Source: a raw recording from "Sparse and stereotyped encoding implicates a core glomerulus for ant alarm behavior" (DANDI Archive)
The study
The authors image odour-evoked calcium responses in the antennal lobe, the brain's first smell centre, of living clonal raider ants (Ooceraea biroi), and ask how alarm pheromones are represented across glomeruli and how alike this is between individuals.

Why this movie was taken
It is one of many recordings in which ants receive an alarm pheromone, a general odorant or paraffin oil (negative control); the same ant has other trials, including a repeat of this odour. Here a worker 91-98 days into adulthood receives 3% 6-methyl-5-hepten-2-one from 2.3 to 7.3 s. Olfactory sensory neurons express GCaMP6s (ObirOrco-QF2, 15xQUAS-GCaMP6s), brighter when calcium rises. Right antennal lobe, two-photon; up lateral, right anterior, though the picture may be rotated or mirrored. Left: fluorescence, dim planes brightened. Right: rise over the first two volumes, 0 (black) to +150% (white); falls are not shown. Maximum projection of 8 of 33 planes, 15 µm apart (35-140 µm deep), so depth is lost. 40 volumes, about 1.2 s apart, 0-47.18 s; 0.385 µm per pixel. Sideways shifts were corrected, but not bleaching or depth drift; movement can cause speckle, patches or bright edges at right.

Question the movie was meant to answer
Does fluorescence in the lobe change around this odour, and if so where, when and for how long?

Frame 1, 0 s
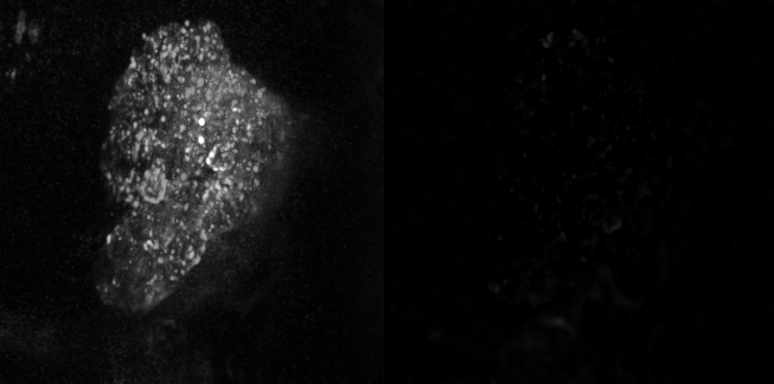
The antennal lobe is at rest here, before any odour, with its sensory axon terminals holding only baseline calcium. Olfactory sensory neurons in the antenna carry odorant receptors that work with the co-receptor Orco. In insects, neurons sharing a receptor generally send their axons to the same glomerulus, and clonal raider ants have about 500 of these. There they contact projection neurons, which carry the signal to higher brain centres, and local interneurons. Because GCaMP6s is expressed in the sensory neurons, this movie reports the input to the lobe rather than its output.

The packed axons fill the lobe with resting fluorescence and make it stand out from the surrounding brain. The many bright specks are probably axon swellings or clumped indicator, and a larger ring-like profile may be the rim of a glomerulus; neither brightness by itself means activity.

6-methyl-5-hepten-2-one, a volatile ketone, should open receptor channels in the neurons tuned to it, so that spikes bring calcium into their terminals. The test is whether a few glomeruli or many respond, and for how long. The rise map is nearly empty, as expected when this volume is part of its own baseline; its faint flecks probably reflect noise or slight movement.

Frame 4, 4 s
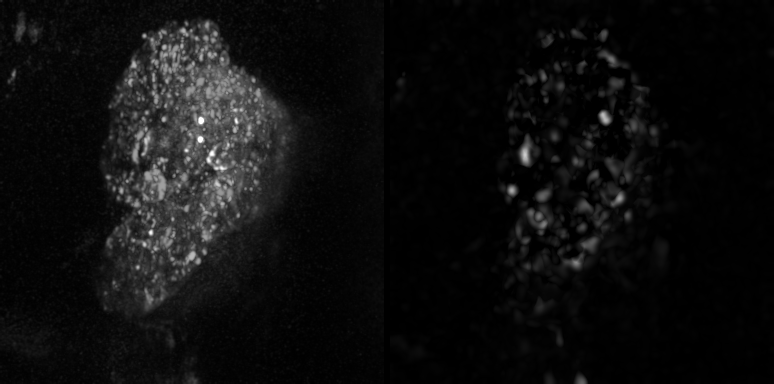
The sensory terminals may be starting to respond, but the lobe is also moving, so the two are mixed. The odour begins at 2.3 s. The rise map is nearly empty at 1 s, shows a few compact patches at 2 s, and has stronger ones by 4 s. The clearest, one at the lobe margin and one near the centre, keep their places and brighten over two successive volumes. That fits calcium building up in individual glomeruli as ketone-sensitive neurons fire, with GCaMP6s lagging behind the spikes.

The tissue itself has shifted, however. The bright hooked structure thins and dims by about a tenth, the ring-like profile fills in, and a dark-centred profile opens at the margin beside the patch there. Calcium entry alone would not dim one structure and rearrange the others; the lobe has probably moved in depth, perhaps as the ant stirs. This probably accounts for much of the speckle across the lobe, and could produce even the strong patches. A widespread response cannot be inferred yet; patches that fade gradually after odour offset would support calcium.

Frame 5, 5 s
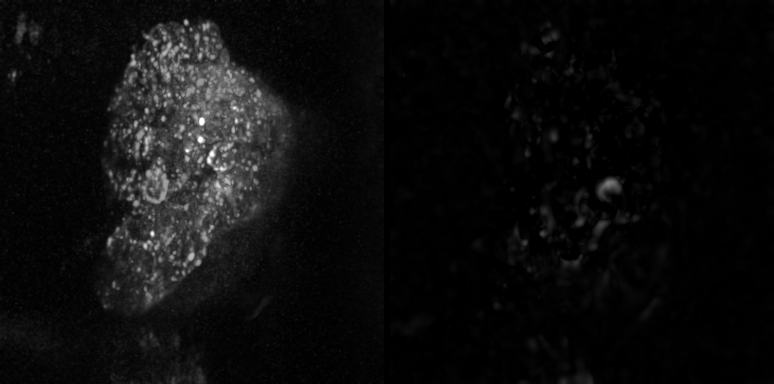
The lobe has largely settled back toward its resting position, leaving one possible odour response. The ring-like profile reappears, the dark-centred marginal profile closes, and most speckle fades. The strong marginal and central patches also vanish although the odour stays on until 7.3 s. GCaMP6s usually loses its signal more slowly than this, so those patches, which I read as possible calcium build-up, were probably mostly movement.

Against this quieter background, a compact crescent, about the size expected of a glomerulus, now stands out about 13 µm from the hooked structure, where the rise was weaker and patchier at 4 s. Sensory terminals carrying a ketone-sensitive receptor may be filling with calcium there, roughly 3 s into the odour. The fluorescence at this spot is no higher than at rest, however, so any rise lies in a dimmer plane hidden by the projection. An arc can also be the edge of a slightly displaced structure, so persistence in place is the test. The rest of the lobe shows only weak, scattered rises, so a widespread sensory input is not supported so far.

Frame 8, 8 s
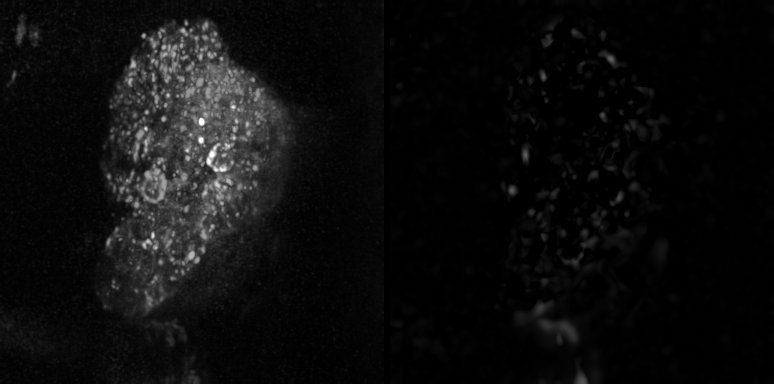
The crescent did not last: it is much weaker at 6 s and gone by 7 s, while the ketone is still arriving. Terminals under continuous drive would be expected to hold calcium longer, so my reading of it as a possible odour response is weakened. A brief input that adapted quickly remains possible, but movement is at least as likely.

A band that strengthens along the lobe's edge at 6 s disappears just as fast, alongside faint curved rises in the tissue outside the lobe. Structures sliding through the imaged planes would explain both. At 7 s the lobe is nearly quiet.

At 8 s, just after the odour ends, small flecks return across the lobe and patches appear in tissue beyond its tip, which suggests renewed movement. The hooked structure begins to differ from the rest: its fluorescence is now about 12% above rest, after about 6% at 6 and 7 s, while other equally bright parts of the lobe have not brightened this much. Its sensory terminals may be starting to gain calcium, a few seconds after odour onset, but one small rise needs to grow before it counts as input.

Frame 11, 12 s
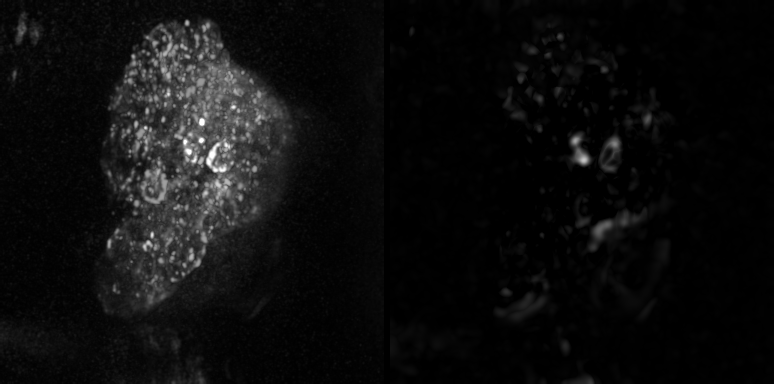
The hooked structure is now gaining calcium signal, and a neighbouring site joins it, giving the first rises that are hard to explain by movement. The hooked structure is about 17% above rest at 10 s, 22% at 11 s and 29% at 12 s, with the gain spread around its existing outline as a hollow ring. At 10 s the lobe is back close to its starting position, matching the 0 s volume about as well as the two baseline volumes match each other, so a depth shift is a poor explanation for this brightening. The sensory terminals of one glomerulus are probably filling with calcium, the ring marking axons around its rim.

The compact patch beside it is barely visible at 10 s, clear at 11 s and about 60% above rest at 12 s, when several swellings among the axon terminals brighten together. A second glomerulus may be responding later.

The rise continues after the ketone stops at 7.3 s, but that does not exclude an odour response. Odour takes time to reach the antenna and calcium to build; in this ant's trial with another alarm pheromone, one glomerulus begins to brighten near 6 s and peaks near 10 s. In fly sensory axons, too, odour-evoked calcium can outlast the odour (PMC5960692).

By 12 s, bands along the lobe's edge and near its tip suggest that movement has resumed, so the patch's final increase is less certain.

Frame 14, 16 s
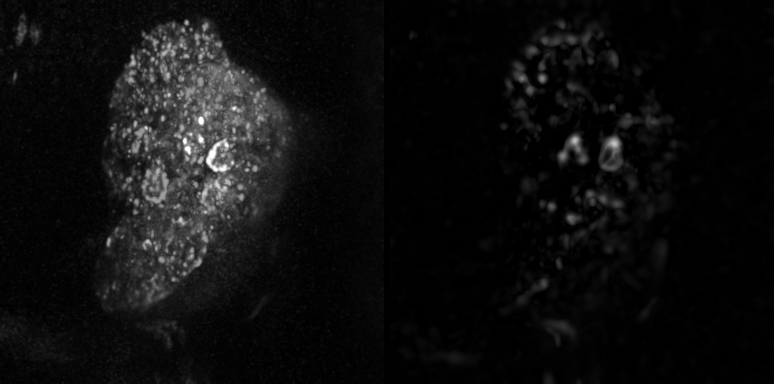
The two mid-lobe sites hold their rise through the whole interval, as expected if calcium in their sensory terminals is still being driven or is clearing slowly. The hooked structure reaches about 40% above rest by 16 s, more than 8 s after the ketone stopped, and it brightens in place: its hooked outline stays nearly the same while the signal around it grows. The ring-like profile elsewhere in the lobe does not brighten. Both sites stay raised while the band along the lobe's edge fades, so they do not simply follow that movement.

The compact patch is less straightforward. It opens from two joined spots into an arch by 15 s because further swellings brighten beside the first ones. These could be more terminals of the same glomerulus gaining calcium, or swellings brought into view by a small depth shift.

Small rises also gather across the lobe's upper part and, by 16 s, below the hooked structure, where a second ring-shaped profile comes into view. That probably reflects the tissue drifting from its baseline position rather than late, widespread sensory input.

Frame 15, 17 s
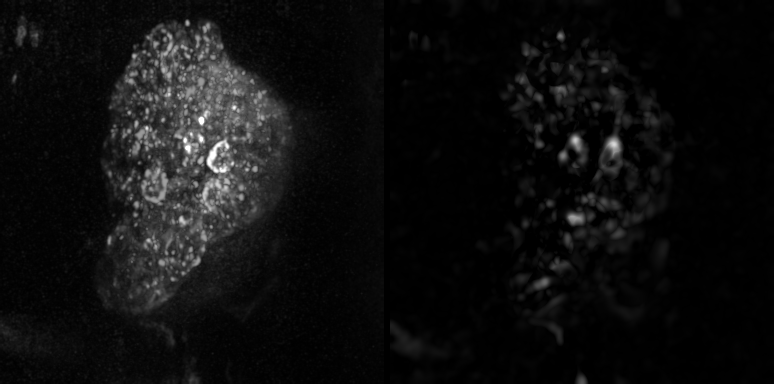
The two mid-lobe sites still hold their rise while the tissue around them shifts again, which favours calcium in their sensory terminals. The hooked structure has been brightening or bright for about 8 s, now almost 10 s after the ketone ended. The compact patch closes from an arch into a ring of swellings, matching the hollow form of the hooked structure. In honeybees, stained sensory axons branch mainly in the outer region of each glomerulus (PMC4148592), so two rings could be calcium in the terminals of two neighbouring glomeruli. A faint strand now leads away from the hooked structure's ring, possibly its incoming axons, though one volume cannot establish that.

Elsewhere, the rises at the lobe's upper edge break up into small flecks that spread across the lobe, a new ring-like profile appears near that edge, and patches return outside the lobe. That points to renewed depth movement. The two sites outlast this reshuffling; movement may add to the patch's changing outline, but less easily explains the hooked structure's steady brightness. The spot below them, already present at 16 s, strengthens and needs the same persistence test.

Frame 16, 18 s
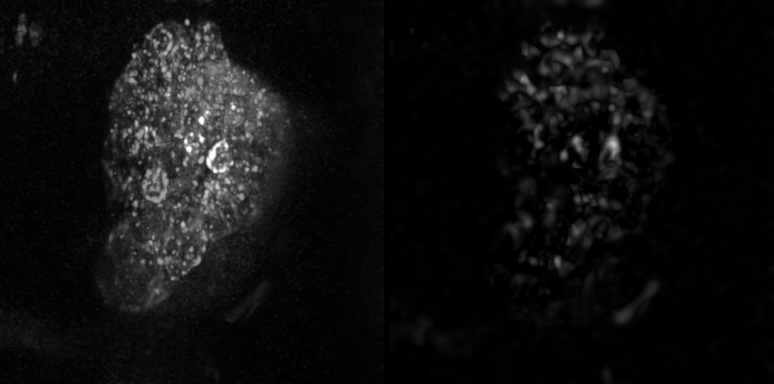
The two mid-lobe sites, which probably hold lasting calcium in their sensory terminals, dip slightly together as the lobe moves again. The hooked structure falls from about 38% to 32% above rest, and the lower part of its ring dims a little. The compact patch beside it also loses about a fifth of its gain and its ring breaks into separate spots. A shared small dip within one volume fits a depth shift better than calcium clearing from both glomeruli, but most of the gain at each site remains.

That movement is well supported: curved rises spread through the upper lobe, and a streak of tissue appears outside the lobe in the fluorescence itself. The spot below the pair fades almost completely, failing its persistence test, so it was probably movement. The strand above the hooked structure is now beaded, leaving my reading of it as incoming axons unproven. The hooked structure's site, raised for nearly 10 s, is the steadiest candidate for ketone-evoked calcium.

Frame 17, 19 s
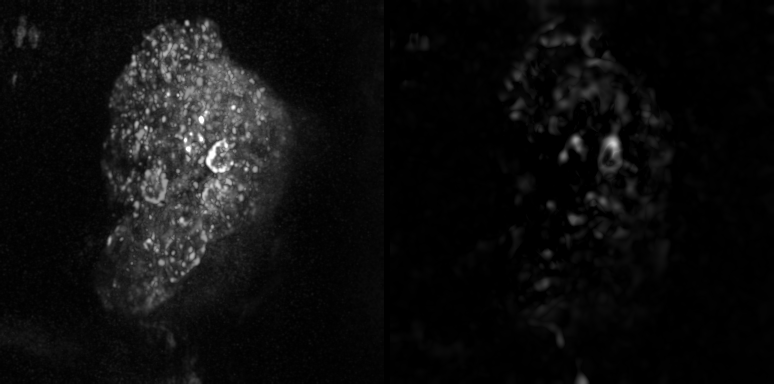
As the lobe settles, the hooked structure regains its small loss while the compact patch beside it does not, so the patch may be starting to clear its calcium. The hooked structure returns to about 39% above rest and the lower part of its ring fills in again, so its 18 s dip was probably a brief depth shift. The patch rejoins into an arch like the one at 15 s, but its fluorescence keeps falling, to roughly 70% of the gain it had at 12 to 17 s. Two glomeruli carrying different receptors could clear calcium at different rates, although movement still alters the patch's outline.

Movement is easing but has not stopped: the curved rises in the upper lobe weaken and the ring-like profile near its upper edge disappears, while the streak outside the lobe is replaced by tissue appearing beyond its tip.

The hooked structure has now been raised for nearly 11 s, 12 s after the ketone ended, and its outline has hardly changed. The beaded strand above it has shrunk to a short stub, further weakening my reading of incoming axons.

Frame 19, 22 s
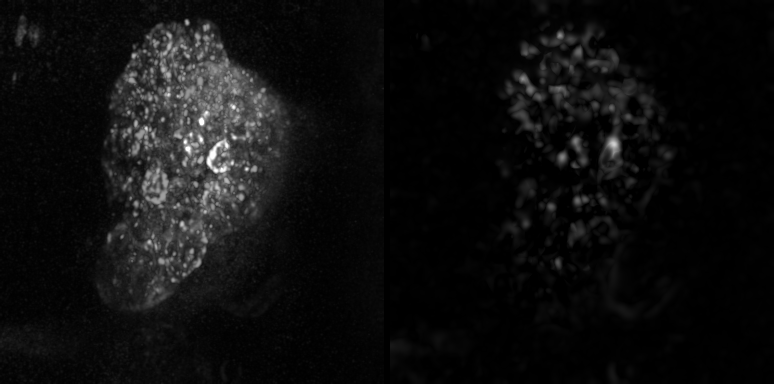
The lobe is moving again, but the calcium signal at the two mid-lobe sites changes little. The hooked structure stays between about 35% and 39% above rest at 21 and 22 s, and its lower part dims only slightly. The compact patch's arch comes apart into spots at 21 s, yet its overall fluorescence is no weaker at 22 s than at 21 s. Movement is therefore redrawing the patch's outline without removing its gain.

By 22 s small rises and incomplete rings cover much of the lobe, while a faint arc appears outside it and the tissue beyond its tip has gone. That is better explained by displacement than by widespread sensory input more than 14 s after the ketone ended.

The hooked structure, raised for about 13 s, remains the steadiest calcium candidate; terminals that empty slowly, or neurons still firing, could keep it there. The strand above it returns in the same place, so it is probably a real structure, possibly axons, but its visibility seems to vary with movement.

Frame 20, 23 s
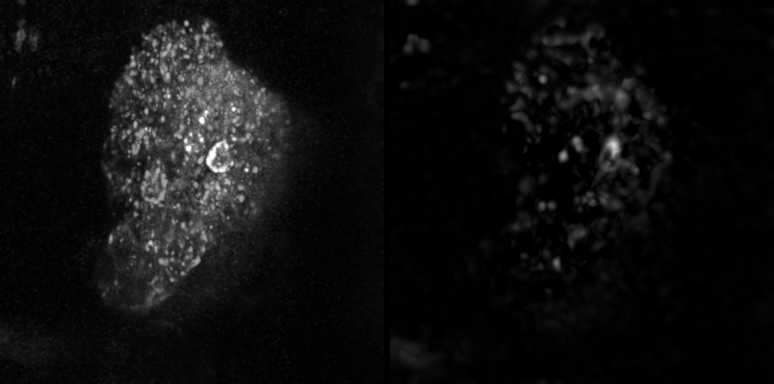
The lobe is still displaced, and most rises are being rearranged rather than joined by a clear new sensory input. The incomplete rings across the upper lobe give way to a band along its upper edge and a diffuse patch farther in, the arc outside the lobe fades, and a patch brightens in tissue well away from it. Sensory terminals would not exchange calcium between such places within one volume, whereas tissue sliding in depth could.

The hooked structure holds its calcium signal through this, about 39% above rest and raised for more than 14 s. Its fluorescence looks more like a complete ring because its bright rim is joined by a slightly brighter far side, but the outline itself is nearly unchanged. The compact patch beside it loses its lower part, leaving two main spots in place; these could be individual axon swellings holding calcium or simply in better focus. Nearly 16 s after the ketone ended, the hooked structure's steadiness through repeated shifts favours lasting calcium over a depth change.

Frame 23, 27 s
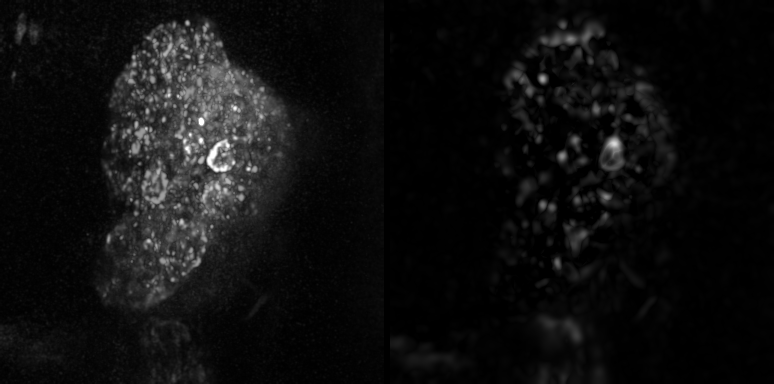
The lobe keeps shifting in depth, and only the hooked structure holds a strong rise throughout, now for about 18 s and more than 19 s after the ketone ended. It stays between 33% and 41% above rest, dipping slightly at 25 s and recovering by 27 s. The compact patch beside it dips and recovers at the same volumes, going from two spots back to a loose ring. That shared ripple is probably imaging depth, but it is small beside the hooked structure's lasting gain, which fits calcium held in its sensory terminals. The patch has lost close to a third of its peak gain, as slowly clearing calcium would.

The diffuse patch in the upper lobe lasts through 25 s, then breaks up by 27 s, too abruptly for ordinary calcium clearance. A second ring-like profile below the hooked structure returns at 24 s, as at 16 and 17 s, and tissue beyond the lobe's tip returns at 27 s, both consistent with movement. The band along the upper edge persists, but an edge is where lasting displacement would show. No new sensory input is evident.

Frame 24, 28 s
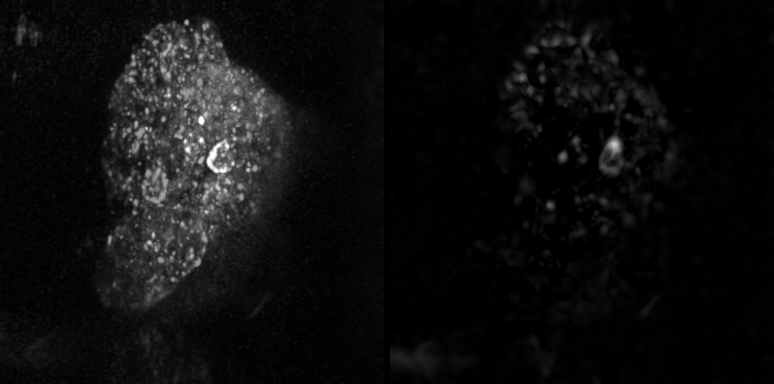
The lower lobe settles while the upper lobe is still shifting, and the hooked structure's rise outlasts both, now for about 19 s and nearly 21 s after the ketone ended. Below it, most of the spots and the broader patch seen at 27 s fade within one volume, and tissue beyond the lobe's tip nearly disappears. Sensory terminals across several glomeruli would be unlikely to clear calcium together that fast, so those rises were probably displacement. In the upper lobe, the edge band breaks into small pieces and flecks spread inward, which again suggests sliding tissue rather than new input.

The hooked structure stays about 39% above rest with a clearer hollow centre, and the main spots of the compact patch beside it keep their places although the loose ring joining them opens. Lasting calcium in the hooked structure's terminals is the simpler reading, since its brightness hardly changes as its surroundings settle, although some contribution from a lobe resting slightly away from its baseline depth remains possible.

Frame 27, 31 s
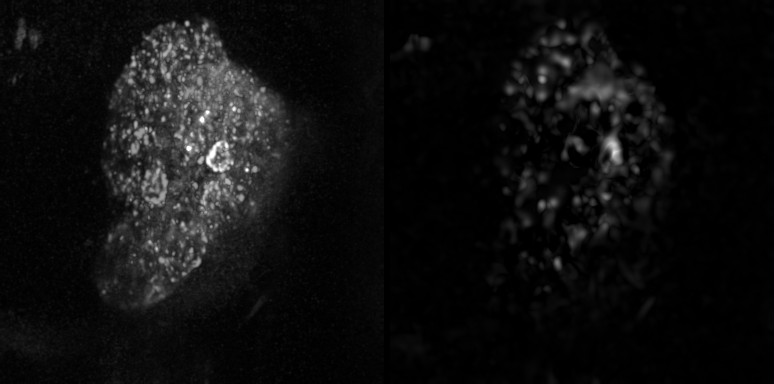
The lobe seems to return to a displaced position it has held before, so this interval shows little sign of new sensory input. By 31 s the hooked structure's fluorescence looks like a nearly complete ring and a diffuse rise strengthens in the upper lobe, the same pairing seen at 23 s. Small rises spread through the lobe too, and a pair of structures well outside it brightens from 30 s. Calcium entering sensory terminals would not explain that outside change, whereas a shared depth shift could explain them all. Tissue beyond the lobe's tip, strong at 29 s and gone by 31 s, also shows motion.

The hooked structure stays raised, now for about 23 s and 24 s after the ketone ended. It is about 40% above rest at 29 and 30 s; at 31 s one side brightens while the opposite lower part dims, and its overall level slips to about 32%. The compact patch goes from arch to spots and back with little change in total brightness. These uneven, one-volume changes are probably depth, riding on a larger signal that persists and is better explained by lasting calcium.

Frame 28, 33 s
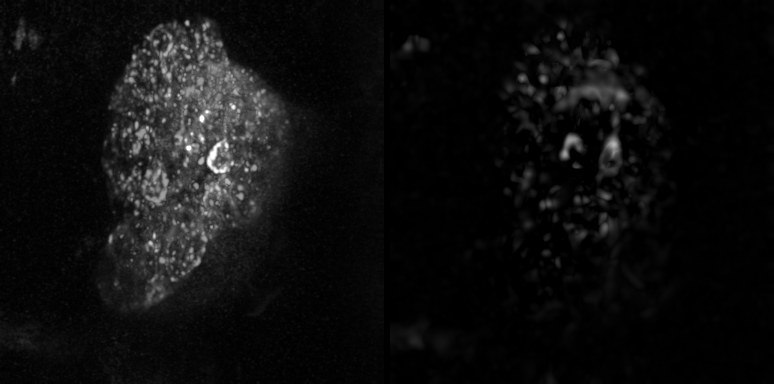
The lobe shifts partway out of its displaced position, and the two mid-lobe sites change in opposite directions on the rise map within one volume. The hooked structure's fluorescence opens from a nearly complete ring to a hook, and its rise loses the strong one-sided peak, becoming a dimmer, more even ring. The compact patch beside it brightens into a clear arch. Two glomeruli could differ in calcium, but this exchange coincides with movement and the fluorescence changes far less, so depth is the simpler explanation for the exchange.

Many small rises fade, while a ring-like profile appears near the upper edge and tissue returns beyond the lobe's tip, also fitting movement. The diffuse upper-lobe rise persists as a curved band although the hook has reopened, which loosens the pairing I used at 31 s. Lasting calcium there is possible, but about 25 s after the ketone ended it has no clear link to the odour. The hooked site remains about a third above rest, now raised for about 24 s.

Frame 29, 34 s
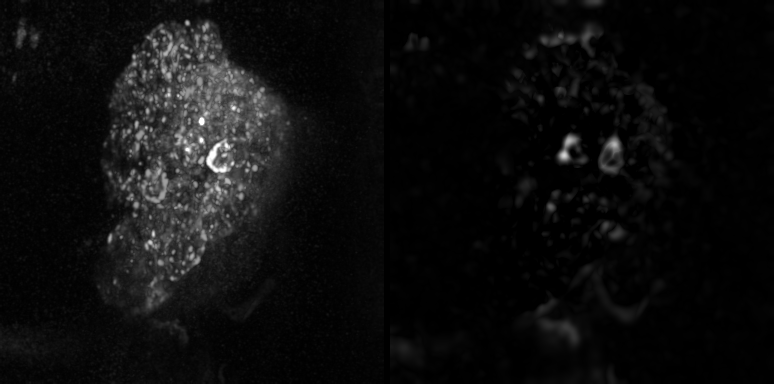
The two mid-lobe sites now stand out as their surroundings fade, but the lobe is still moving, so their sensory terminals need not be receiving new input. The diffuse upper-lobe rise, for which I left lasting calcium open at 33 s, vanishes within one volume; GCaMP6s would normally decay more slowly, so that rise was probably displacement. At the same step a band appears along the lobe's upper edge, and curved tissue comes into view beyond its lower tip, in the fluorescence as well as the rise map.

The hooked structure keeps a similar hollow ring, about 43% above rest, raised for about 25 s and now nearly 27 s after the ketone ended. In the compact patch beside it, one swelling brightens and the arch closes toward a ring, but its overall fluorescence is unchanged, so this is probably depth rather than fresh calcium. The hooked structure's survival through the reshuffling supports lasting calcium in one glomerulus and leaves it possible in the second. The strand above it nearly disappears, consistent with its earlier dependence on movement.

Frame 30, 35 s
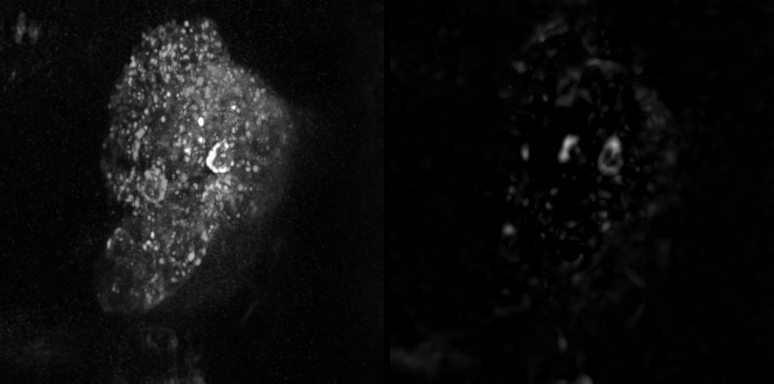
The hooked structure's signal is almost unchanged while the tissue around it is reshuffled again, so the calcium in its sensory terminals is steady rather than newly driven. The lobe now sits in a position much like that at 8 s, yet the hooked structure is about a quarter brighter than it was then. Similar position with a different brightness favours lasting calcium over a depth change. It has been raised for about 27 s, nearly 28 s after the ketone ended.

The compact patch beside it loses the far side of its ring and its strongest spot dims, leaving a short bar; losing one side in a single volume fits a depth shift better than calcium clearing evenly from a glomerulus.

The curved upper-lobe band that vanished at 34 s partly returns as the edge band breaks into faint streaks, which strengthens the reading of both as displacement. Beyond the lobe's lower tip, the curved tissue disappears and other structures come into view farther out. Two compact spots appear near the lobe's margin, but with so much movement they could be axon swellings shifting into view, and need to persist before they count as input.

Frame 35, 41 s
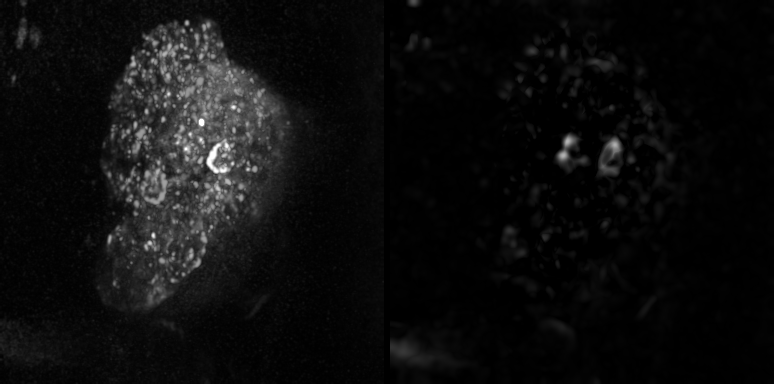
The two mid-lobe sites remain raised, the hooked structure now for nearly 33 s and nearly 34 s after the ketone ended, with no sign of a new, widespread sensory input. The hooked structure stays 36% to 44% above rest. At 39 s its ring is rounder and fuller, and by 40 s it has narrowed slightly, so imaging depth probably shapes its details while calcium in its terminals sustains the larger gain. The compact patch keeps its two main spots throughout, and at 41 s the lower one brightens with a small side branch while the hooked ring barely changes. Fresh calcium in those terminals is possible, but similar one-volume changes have accompanied movement before.

Of the two margin spots that needed to persist, one is gone by 36 s; the other fades at 39 s, returns at 40 s and becomes diffuse, more like displacement than sustained input. A patch below the hooked structure, visible from 36 to 39 s, disappears by 40 s as curved tissue replaces other structures beyond the lobe's tip, so it too was probably movement.

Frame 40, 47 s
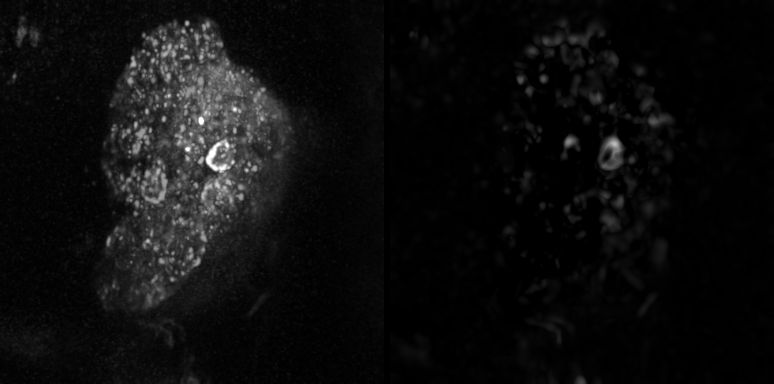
The hooked structure probably still holds raised calcium at the end, 34% to 38% above rest throughout this interval and nearly 40 s after the ketone stopped. Its ring looks rounder at 42, 45 and 47 s and narrower, with a lower tail, at 44 and 46 s, but these depth-related changes are small and its brightness shows no clear decline. The compact patch has faded to about a quarter of its peak gain. Its lower spot is strong at 41 and 46 s but nearly lost at 47 s; calcium would not be expected to come and go so quickly, so the fresh input I allowed at 41 s now looks unlikely.

At 47 s, rises spread through the upper lobe and below the hooked structure, where a ring-like profile reappears as at 24 s, again suggesting displacement.

Across the recording, sensory input to the lobe was sparse: one glomerulus probably gained calcium from about 8 s and kept it, and a neighbour gained and slowly lost some. That the ketone caused this is likely but unproven, because the signal at the hooked structure has not recovered and a lasting depth change could add to it.

